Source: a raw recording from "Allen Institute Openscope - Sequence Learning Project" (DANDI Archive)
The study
Head-fixed mice on a running wheel passively watch three 2 s natural movie clips (A, B, C) while two-photon imaging covers four visual cortical areas at two depths each. It asks whether cortical neurons come to predict a learned sequence, and whether this is common to several areas.

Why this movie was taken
It is one excerpt of many, not chosen for its content, from a random-order session with no earlier A-B-C training on record. Awake female mouse 703102 (129 days, Cux2-CreERT2;Camk2a-tTA;Ai93) expresses GCaMP6f in upper-layer excitatory neurons; it brightens when a cell fires. Posteromedial cortex (PM), 267 µm deep, 24 min into the session. Left: fluorescence, fixed contrast. Right: dF/F against each pixel's clip median, 0 to +102%, so steady brightness is dark; speckle is noise. 142 frames, 0-59.32 s, about 0.42 s apart, each averaging 4 raw frames; 1.21 µm per pixel; smoothed, motion-corrected by the authors. Onsets (s): B 2.8, 4.8, 18.8, 22.8, 32.9, 38.9, 44.9; A 10.8, 16.8, 20.8, 28.8, 54.9; C 8.8, 14.8, 30.9, 42.9, 46.9, 50.9, 52.9, 56.9; grey otherwise. The mouse runs throughout (3 s means 29-55 cm/s). Single plane; averaging blurs fast events.

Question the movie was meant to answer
Which PM cells, if any, change fluorescence, when, and is this related to the clips, grey screen or running?

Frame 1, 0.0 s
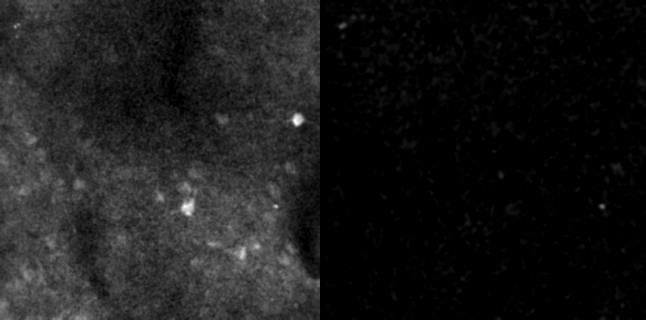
This is a sheet of PM, a higher visual area, in which Cux2-lineage excitatory neurons carry GCaMP6f. Spikes open voltage-gated calcium channels, calcium binds the sensor, and the soma brightens within tens to hundreds of milliseconds, then fades more slowly, so each frame here pools any spikes from a short burst. PM neurons receive input from V1 and thalamus. Running changes visual cortical activity, and in PM faster running often goes with lower activity while a stimulus is shown (PMC8967903). The experiment asks whether these cells fire to particular clips, and, in an animal with no A-B-C training on record, this excerpt should show responses before any learned order.

At this moment the screen has been grey for 1.2 s, clip B is 2.8 s away, and the mouse is running. The population is close to its baseline: several somata stand out in raw fluorescence, including one very bright, compact cell and a cluster lower in the field, yet they are dark in dF/F, so their brightness is steady and reports resting calcium or sensor level rather than firing. Only two tiny spots far apart, each smaller than a soma, are clearly raised, by about 40-50%, perhaps points on axons or dendrites. The dark, cell-free bands are probably blood vessels, shading the tissue beneath. So running alone is not visibly driving widespread somatic activity here.

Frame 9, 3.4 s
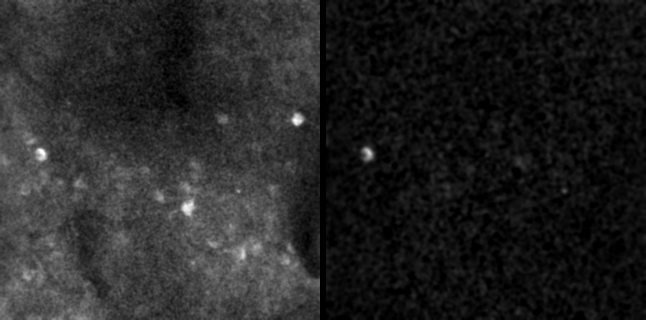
PM activates a small group of structures during the grey screen, before clip B appears. Two tiny spots, already raised at 0.0 s, peak at about 0.4 s; a hazy patch larger than a soma brightens at 0.4-0.8 s; and one neuron then fires strongly. Its soma is only a faint ring at 0.4 s, exceeds the top of the dF/F range by 0.8 s, is brightest at 1.7 s and dims to a partial ring by 3.4 s. GCaMP6f is mostly kept out of the nucleus, so the ring is cytoplasmic calcium. A fade lasting more than a second suggests a long burst, probably with further spikes while calcium was being pumped out.

Clip B cannot have started this event, and its onset at 2.8 s does not clearly change the decline. Grey-related, recurrent or running-related input are all possible. The patch could be neuropil or an out-of-focus cell, and its rise just before the soma hints at shared input. Other somata stay near baseline, so there is no population-wide burst.

At 3.4 s, dF/F rises weakly and diffusely across the field. This could be neuropil responding to B, but brain movement during running could also do it, and one frame cannot decide.

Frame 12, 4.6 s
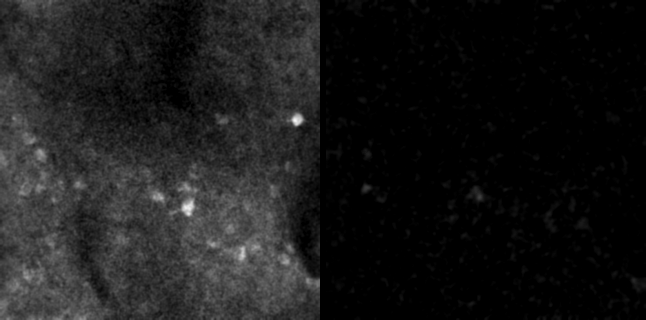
The first PM neuron finishes its event while clip B plays: its somatic dF/F falls clearly by 3.8 s and is almost at baseline by 4.6 s, as expected once firing has slowed or stopped and calcium is being pumped out and unbinding from GCaMP6f.

As it fades, a few other neurons become briefly active. One near it and two beside the steadily bright cluster peak at 4.2 s, with only faint signs at 3.8 s, and are already fading by 4.6 s. These rises are smaller and shorter than the first cell's, so probably reflect fewer spikes. Their peak comes about 1.4 s into B, so a particular passage of the clip could have driven them, but recurrent or running-related input could too. B repeats at 4.8 s, so a clip-driven response should recur near 6.2 s.

The diffuse rise lasts to about 4.2 s and falls field-wide by 4.6 s, with B still on. That argues against a sustained neuropil response, but a transient one or tissue movement remains possible.

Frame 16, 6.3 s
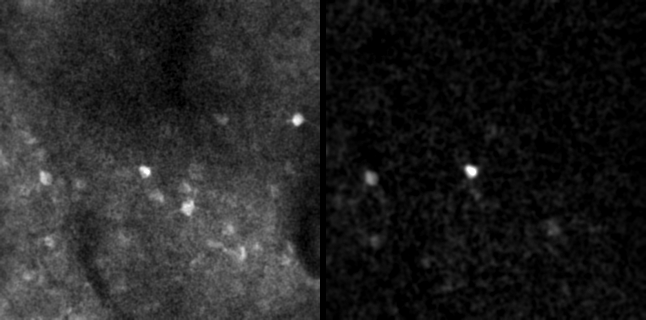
Several PM neurons fire one after another during the second B, after a near-silent field at 5.0 s, and two of them repeat from the first B. A soma in the dim, sparsely labelled region peaks at 5.5 s and fades by 5.9 s. Near the steadily bright cluster, one neuron rises faintly at 5.5 s, strongly at 5.9 s, and exceeds the dF/F range at 6.3 s, probably from accumulating spikes. The cell below it peaks earlier, near 5.9 s, and is fading. Another neuron, far to its side, appears only at 6.3 s.

The two cluster-side cells are the same pair that peaked at 4.2 s, so both fired 1.1-1.5 s into each B, and a passage of the clip may help to drive them. The lower cell responds about equally both times (roughly 30-40%), whereas the upper one grows from about 20% to 100%. A fixed visual drive alone would not predict that growth; brain state or recurrent input may vary the response.

The diffuse rise recurs about 0.7 s into B, as before, favouring a neuropil response. The field does not shift sideways measurably, so lateral movement is an unlikely cause, but axial movement remains possible, including for the abrupt, modest cell, where neighbouring somata dim. Stable bright somata argue against movement explaining the strongest event.

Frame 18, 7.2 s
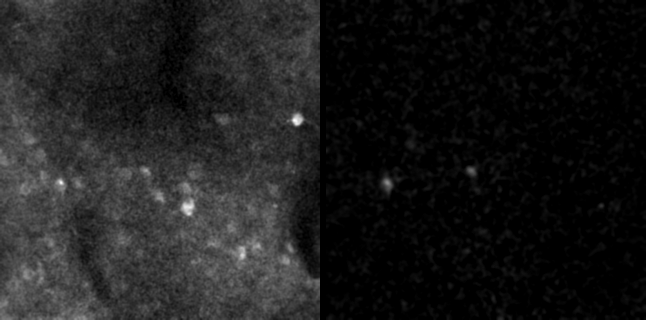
The strongest PM responder has passed its peak. Its soma falls below the top of the dF/F range by 6.7 s and is clearly weaker by 7.2 s, as expected if firing slows or stops while calcium is cleared and leaves GCaMP6f. The decline starts before B ends at 6.8 s, so clip offset did not trigger it.

The far-side neuron active at 6.3 s is nearly gone by 6.7 s, suggesting only a short burst. Beside it, a separate neuron rises faintly at 6.7 s and clearly by 7.2 s, across the change to grey. Its spikes could be driven by late B, the offset or recurrent input; one event cannot distinguish them. Axial movement could swap these two cells in and out of focus, but the steady bright somata stay put, arguing against a large sideways shift.

The diffuse signal falls by 6.7 s, about 1.9 s after onset, much as in the first B. That modestly supports a clip-timed neuropil response, though movement remains possible.

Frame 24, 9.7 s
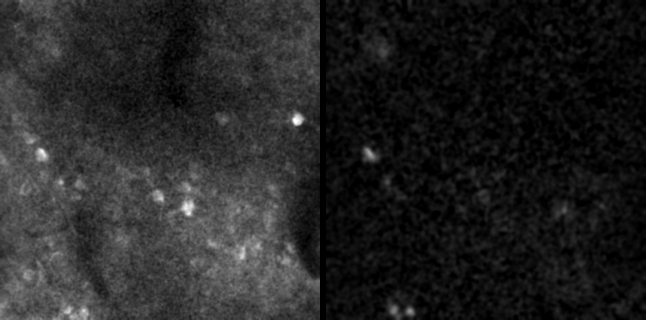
Two PM neurons fire before clip C can have driven them. The far-side cell active at 7.2 s fades, then fires again, jumping to a bright peak by 8.4 s on grey, about 1.6 s after B ended. This second burst weakens my suggestion that late B or its offset drove that cell. The second neuron shows a faint ring at 8.4 s and exceeds the dF/F range at 8.8 s, just as C begins. It lies exactly where the strong burst of the opening grey did, so it is the same cell, again firing late in a grey period. The same tiny spots and hazy patch accompany it again: the spots rise from 7.2-7.6 s, and the patch, faint at 7.6 s, peaks with the soma at 8.8 s. A repeated order points to shared input tied to grey or to the end of B. Both somata decline by 9.3 s, the far-side cell almost to baseline by 9.7 s, as calcium is cleared.

After C onset, one soma at the tissue's lower edge brightens at 9.3 s and a second joins it by 9.7 s, so C could have driven them.

The diffuse rise returns at 8.8-9.7 s, soon after onset, as with B, and is missing on grey at 7.6-8.4 s. That favours an onset-linked neuropil response, though axial movement remains possible.

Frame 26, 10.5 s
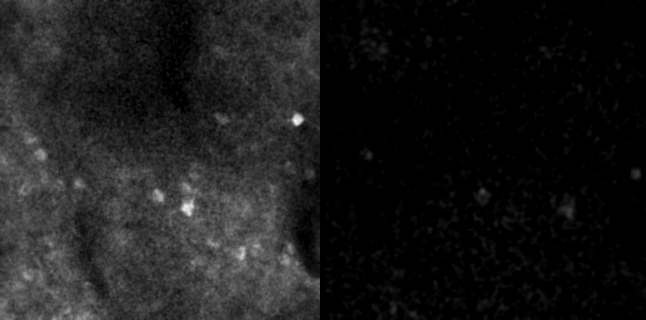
PM falls back toward baseline in the last second of C. The strongest earlier responder still active, which fired before C could have driven it, fades steadily to a faint remnant by 10.5 s, as expected once calcium is cleared after a burst. The two lower-edge somata end differently: one is gone by 10.1 s while its partner briefly stays bright, then almost disappears by 10.5 s. Such abrupt losses are fast for GCaMP6f after a burst, so movement probably helped carry them out of view, and I trust their apparent response to C less.

A soma to one side of the steadily bright cluster peaks modestly at 10.1 s, about 1.3 s into C, so C could have driven it. A small, weak soma beside the dark vessel appears only at 10.5 s; with sharper neurites on steady cells at that moment, a focus shift could explain it.

The diffuse signal also falls by 10.5 s, 1.7 s after onset, while C is still on. It resembles B's time course, favouring a transient neuropil response shared across clips, though the focus change may contribute.

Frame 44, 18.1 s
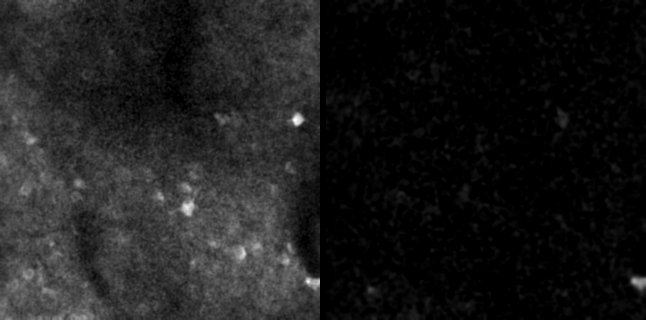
One PM neuron beside the dark vessel fires a strong burst on grey. It is near baseline at 13.5 s and above the dF/F range by 13.9 s, 1.1 s after A ended and before C, and it peaks at 14.3 s. Calcium also lights a process leaving the soma, probably a dendrite. C cannot have started this event; A's offset, recurrent input or running could have. By 15.6 s the soma is much dimmer, and by 16.8 s almost at baseline, as firing stops and calcium is cleared.

The neuron that burst late in the two earlier grey periods stays silent in this one, as do its hazy patch and tiny spots. So grey by itself is not enough to drive them. This grey follows A, so the preceding clip may matter.

Other activity is sparse. A lower neuron is modestly active at 13.0 s. One of the lower-edge somata from the previous C returns at 16.0 s, 1.2 s into this C, which supports a C-related drive. An edge cell is bright at 18.1 s, 1.3 s into A; A could drive it, but one event cannot show that.

The diffuse rise returns by 0.8 s into C and is gone by 16.8 s, yet is missing 1.0 and 1.3 s into the two A presentations. So my suggestion that all clips share it looks too broad: it may be limited to B and C, or briefer during A.

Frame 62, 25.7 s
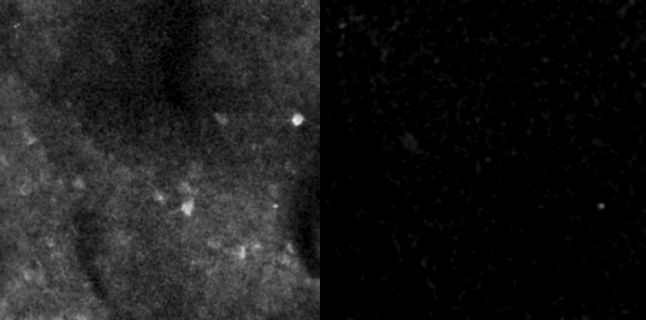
PM now shows a repeatable B response. A soma next to the steadily bright cluster is active at 20.2 s, 1.4 s into B, and again at 24.4 s, 1.6 s into B. It is the lower cell of the pair active 1.4 and 1.1 s into the first two B clips, so it has followed all four, by roughly 30-40% each time, and stays near baseline late in A, C and grey. Those clips came after grey, B and A, so a passage late in B explains it better than any one transition. A soma beside the narrow vessel fires with it here, more strongly the second time, but was weak or silent in the first two B clips, so it is a less reliable partner. A third neuron, near the large vessel, is active at 18.9-19.4 s and again from 23.1 s. As both B clips follow A, and 0.1 s is too early for B, late A or the transition may drive it instead.

The bright edge cell persists into B at 19.4 s, is gone by 20.6 s, and does not return 1.1 s into the next A. That weakens an A response, as do the different somata lit at 21.9 s.

The diffuse rise appears at 19.4 and 23.6-24.0 s, both early in B, and is again absent at these times in A, supporting clip dependence without excluding movement. On grey at 25.7 s, PM is nearly silent apart from a tiny spot, the same one raised during the first two grey periods.

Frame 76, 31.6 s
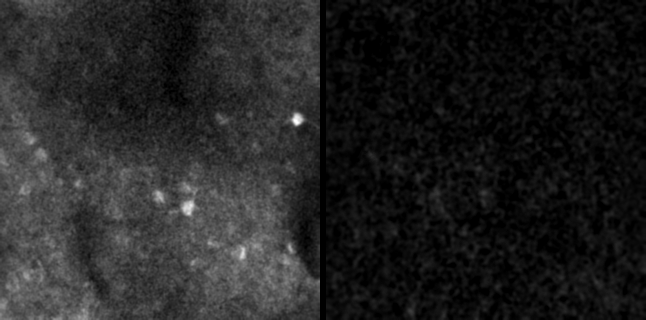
PM's grey-screen neuron fires a third burst, around the change from grey to clip A. Its soma is quiet at 28.2 s and a bright cytoplasmic ring at 28.6 s, in the place of the bursts at 0.8 and 8.8 s. Frame averaging leaves its start within about 0.2 s of A's onset, which is very early for A to have driven it. It is brighter still at 29.0 s, so firing probably continued into A, and A may have prolonged the burst. By 30.7 s it is a faint remnant, and by 31.6 s its dF/F is lost in the noise as calcium is cleared.

The tiny spots and the hazy patch rise much earlier, at 25.7-26.5 s, about 0.9-1.7 s after B gave way to grey. They fade to traces by 27.8 s although the screen stays grey, so they look more like a transient response to the clip's end than a steady response to grey. Here the soma follows them by more than 2 s, so patch and soma are linked loosely at best.

The diffuse rise is absent 0.6 and 1.9 s into A, then returns 0.7 s into C, strengthening the case that a lasting rise accompanies B and C rather than A. Axial movement could still contribute.

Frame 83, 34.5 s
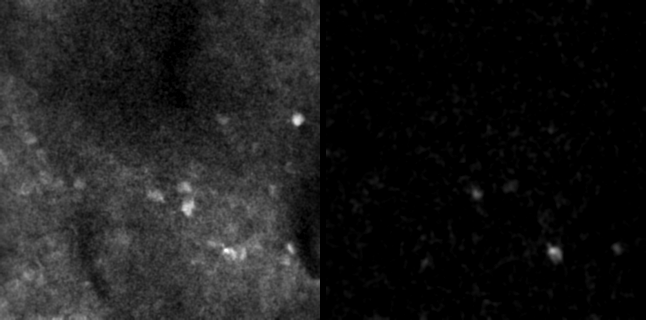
A PM neuron beside the large vessel fires the strongest burst of this interval during late C. Its soma is near baseline at 32.0 s and exceeds the dF/F range at 32.4 s, 1.5 s into C, then dims, with a smaller second rise at 33.7 s, 0.8 s into B, and a trace left at 34.5 s. C could have driven the burst; B could not have started it but may have added spikes.

A lower soma brightens at 32.0-32.4 s, is nearly lost by 33.7 s, and returns at 34.5 s, 1.6 s into B, so it is not C-specific. The lower-edge soma active about 1.2 s into the first two C clips is lit again at 32.0 s, 1.1 s into this one, a third C in succession.

Three somata near the steadily bright cluster rise at 34.1 s, 1.2 s into B. The one that persists at 34.5 s is the cell that followed the previous four B clips. This B comes after C, so the repeat favours B itself over an A-to-B transition. Its narrow-vessel partner shows only a faint rise and is not reliable.

The diffuse rise returns at 33.2-34.1 s, as strong as before, and is gone by 34.5 s, again early in B.

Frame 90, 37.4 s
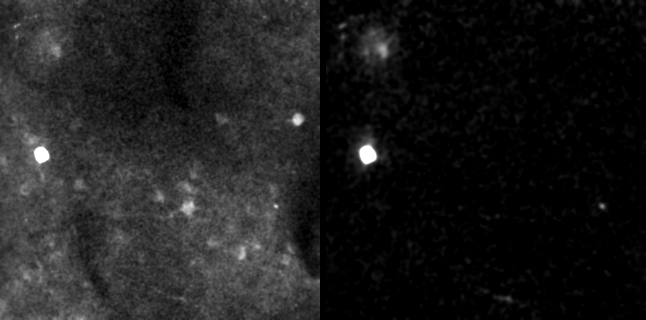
PM's grey-screen neuron fires a fourth and very strong burst, well after B ended at 34.9 s. Its soma is at baseline at 36.2 s, a bright cytoplasmic ring at 36.6 s, and fully above the dF/F range at 37.0 and 37.4 s, with no decline yet, so spikes are probably still adding calcium. The tiny spots lead it, rising at 35.3 s, and the hazy patch follows at 35.8 s; both dip and then brighten again with the soma by 37.0 s, joined by a fine neurite and a beaded process near the patch. Spots, patch and then soma is the order seen in earlier grey periods, so a delayed response to the end of a clip is now plausible, perhaps carried by recurrent input. This stretch has the slowest running so far (29 cm/s), so higher speed is not the cause.

A focus shift is a poor explanation: the field stays aligned and the steady cells hold their brightness while this group changes.

The late-B somata fade by 34.9 s and are gone by 35.3 s. The vessel-side cell never rises beyond its faint spot, so only its cluster-side partner repeats.

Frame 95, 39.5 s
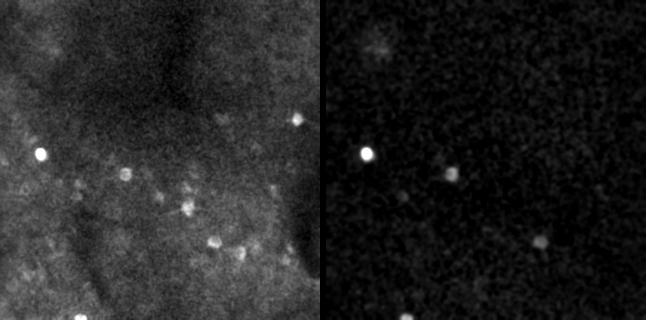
PM's very active neuron is winding down on grey, before B returns. Its soma stays above the dF/F range throughout, so the true peak is hidden, but its saturated core and surrounding halo shrink from about 37.9 s and keep shrinking through B's onset at 38.9 s. Firing has probably slowed while calcium is pumped out; B did not trigger this decline. The hazy patch fades over the same period, which fits shared input but does not prove it.

Three other neurons brighten together by 39.5 s, 0.6 s into B: one between the burst cell and the steady cluster, one below that cluster, and one at the lower edge. The edge cell is already faint at 39.1 s, perhaps too early for B. B onset could drive the other two, though one event is weak evidence.

The diffuse rise also returns at 39.5 s. Because this B follows grey, the rise needs no preceding clip. Axial movement remains possible, although the field shows no sideways shift.

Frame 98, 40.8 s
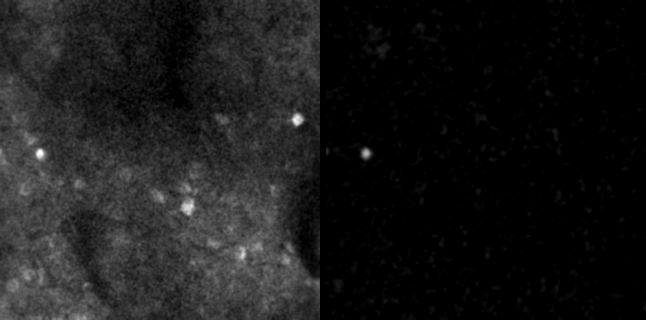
The very active PM neuron is now clearly recovering. Its soma still exceeds the dF/F range at 40.0 s, eases below it by 40.4 s and is much dimmer at 40.8 s. Firing has probably slowed or stopped while calcium is cleared. The hazy patch continues to fade to a trace.

The three neurons active at 39.5 s had only brief events. The lower-edge soma and the one below the steady cluster have nearly vanished by 40.0 s, and the middle soma fades more gradually by 40.4 s. Small bursts would fit, though movement may hasten the sharpest loss at the edge.

Two somata flank the steady cluster. The one on its far side is modestly active at 40.0 s, 1.1 s into B, as it was 1.2 s into the previous B. The other is the late-B cell: it peaks at 40.4 s, 1.5 s into B, at roughly half its usual size. So it has responded in all six B clips, while its vessel-side partner stays silent. The partner is not a reliable B cell, but the cluster-side one still is.

The diffuse rise lasts to 40.0 s and is nearly gone by 40.8 s, with B still on, again transient.

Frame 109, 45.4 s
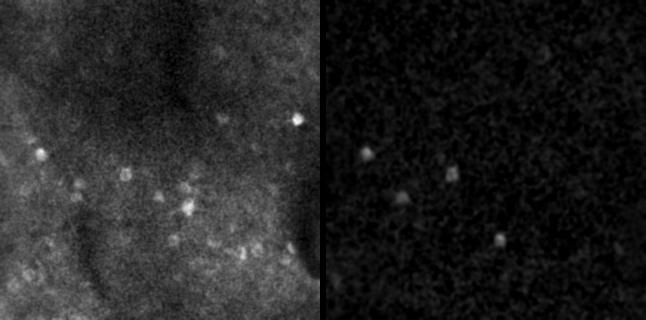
PM's grey-screen neuron fires again around the switch from grey to C. Its soma fades to a dim remnant by 41.7 s, lifts slightly at 42.5 s, then exceeds the dF/F range at 42.9 s. The main jump shares a frame with C's onset, so C may have boosted it, but the small earlier rise and its four earlier bursts, all late in grey, favour grey- or offset-related input. It stays high to 44.2 s and fades by 45.4 s, so further spikes probably came during C. The tiny spots and the hazy patch again lead, brightening by 41.7 s, 0.8 s after B ended, while the soma is still recovering from its previous burst. That order repeats earlier grey periods and supports a common trigger with different delays.

A neuron below the cluster responds clearly at 43.8-44.2 s, 0.9-1.3 s into C. It is the lower soma that brightened 1.1-1.5 s into the previous C, so C may help to drive it.

At 45.4 s, 0.5 s into B, the ring between the burst cell and the steady cluster is active, as it was 0.6 s into the previous B, though it was also faint on grey at 41.7 s. A soma below the cluster lights with it, but at a different position from the one at 39.5 s, so only the ring repeats.

The diffuse rise is weak in C at 43.8 s, is gone by 44.6 s, and returns with B, as before.

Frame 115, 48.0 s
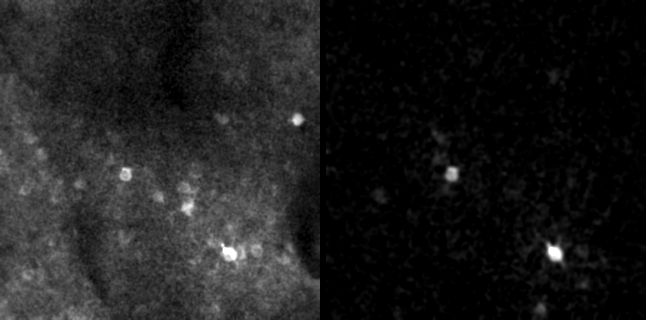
A PM neuron below the steadily bright cluster fires abruptly 1.1 s into C. Its soma is little raised at 47.5 s and far above the dF/F range at 48.0 s, with calcium lighting a short process, probably a dendrite. So steep a rise suggests a dense burst. This cell also fired 1.1-1.5 s into the two previous C clips, so this is a third C in succession and C is a likely contributor. It is not exclusive: it fired late in the B at 34.5 s and rises a little late in this one, at 46.7 s.

The B-linked cell beside the cluster gives a small response at 46.3 s, 1.4 s into B, its seventh in seven B clips.

The early-B ring cell proves less selective than I suggested: it fades by 46.3 s, flickers, then is strongest at 48.0 s in C. The soma that joined it at 45.4 s returns 0.2-0.6 s into C, so it is not specific to B either. A neuron in the dim region is active in both clips, at 45.9 and 47.1 s. A lower-edge soma lit only at 46.7 s may reflect movement.

The grey-screen cell fades to baseline. The diffuse rise ends by 46.7 s, late in B, and returns briefly at 47.1-47.5 s after C onset.

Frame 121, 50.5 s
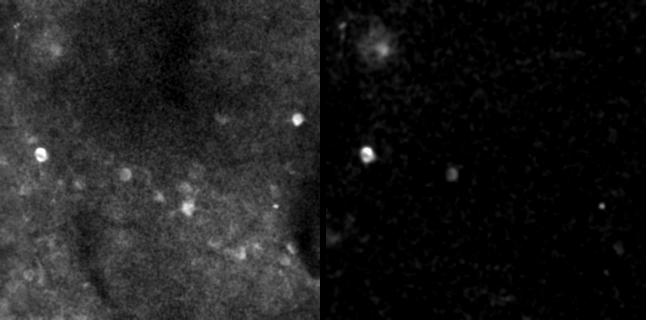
PM's grey-screen neuron starts another burst. Its soma is quiet at 50.1 s and a bright cytoplasmic ring at 50.5 s, before C returns at 50.9 s. This is its sixth burst, and every one has begun late in grey or at its end. Four of them started about 1.6 s after B or C ended. A delayed response to the end of a clip is now the best reading, with recurrent or running-related input still possible. The tiny spots rise first, at 49.6 s, the hazy patch at 50.1 s and the soma last, the same order as before, so a common trigger is likely.

The ring cell almost vanishes at 48.8 s, then saturates at 49.6 s and fades. This second event begins by 49.2 s, around C's offset, so the cell is not tied to B or C alone.

The neuron beside the large vessel is active at 48.4 s, 1.5 s into C, the same delay as its burst in the C at 32.4 s. It stays partly raised on grey, so C may start its firing but does not alone sustain it.

The neuron below the cluster declines from 48.8 s, while C is still on, and is nearly gone by 49.6 s as calcium is cleared.

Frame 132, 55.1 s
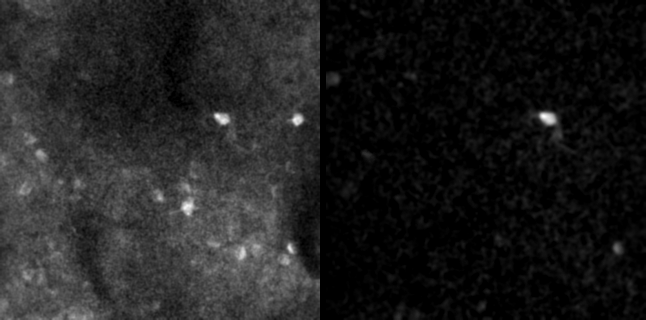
PM's grey-screen neuron peaks and then recovers across two C clips. Its soma fills the dF/F range at 51.3 s, shrinks from 52.2 s and is a trace by 55.1 s, as expected if firing slows and calcium is cleared. C may have prolonged this burst but did not start it. The hazy patch fades alongside it, and the tiny spots fade faster.

The neuron beside the large vessel repeats with C: it brightens at 51.3 and 53.4 s, 0.4-0.5 s into each, and dims between. It also fired 1.5 s into the C clips at 32.4 and 48.4 s, so C seems to favour it, but at no fixed moment in the clip. A soma below the steady cluster joins only the second C.

Two stronger events fit clip onset poorly. An edge neuron is bright by 53.0 s, with a faint process, only 0.1 s after C begins. A dim-region neuron jumps at 54.7 s, with its soma saturated and several branching dendrites lit, 1.8 s into C and just before A. Late C or recurrent input could start it; A could not. By 55.1 s its dendrites have dimmed while the soma stays bright.

A brief diffuse rise at 55.1 s, in A, weakens my B-and-C-only reading.

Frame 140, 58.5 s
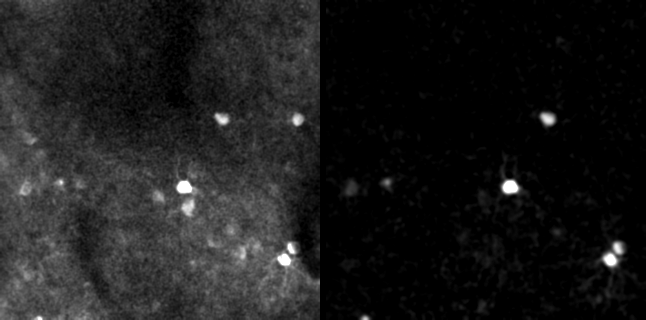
The dim-region neuron's burst peaks during A. Its soma is saturated from 55.5 s, and its branching dendrites, dim at 55.1 s, light again at 55.5 and 56.4 s with a lull at 56.0 s, consistent with repeated bursts whose spikes back-propagate and open dendritic calcium channels. The soma also rises again at 55.5 s. The dendrites are gone by 57.2 s while the soma stays bright beyond 58.1 s. Thin processes clear calcium faster than a soma because of their high surface-to-volume ratio, so they can follow separate bursts that the soma blurs together. A may have prolonged this firing but hardly started it.

Two stronger candidates for C appear late in the clip. A neuron just above the steady cluster is bright by 58.1 s and saturated at 58.5 s with two thin processes, and two neighbours beside the large vessel jump together at 58.5 s, 1.6 s into C, dendrites included. One of this pair is the vessel-side cell already active in the C clips at 32.4, 48.4, 51.3 and 53.4 s, so it has now fired in five of eight. Its timing varies and it is also active on grey, so clip drive is probable but unreliable; shared recurrent input remains possible.

The diffuse rise is faint at 57.2-58.1 s.

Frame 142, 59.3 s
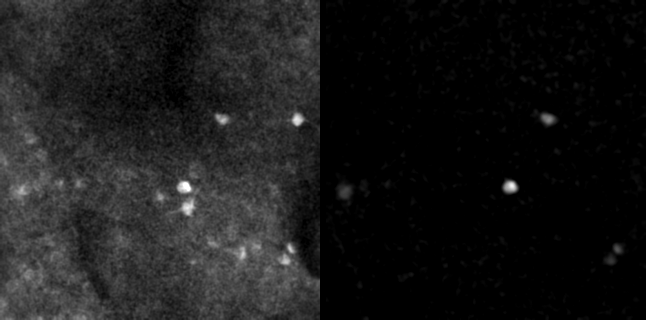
PM's late-C neurons all wind down as the clip gives way to grey at about 58.9 s. The vessel-side pair falls fastest: its saturated member is clearly dimmer by 58.9 s and both are faint by 59.3 s, so their burst was brief and calcium was cleared quickly. The neuron above the steady cluster loses its two thin processes by 58.9 s, while its soma stays saturated until then and is still bright at 59.3 s, again fitting faster clearance in thin dendrites. Steady cells look sharper and gain a process, so a focus shift may speed some losses. Fading near C's end would fit lost clip drive, but a burst that stops by itself would look the same. The dim-region soma fades gradually.

Overall, activity in this excerpt is sparse, but some of it follows the screen. One modest cell beside the steady cluster fired 1.1-1.6 s into all seven B clips. One neuron, a hazy patch and tiny spots became active in every grey period except the one after A; this last grey is too short to judge. Several cells favour C without fixed timing. Continuous running leaves the effect of running itself untested.

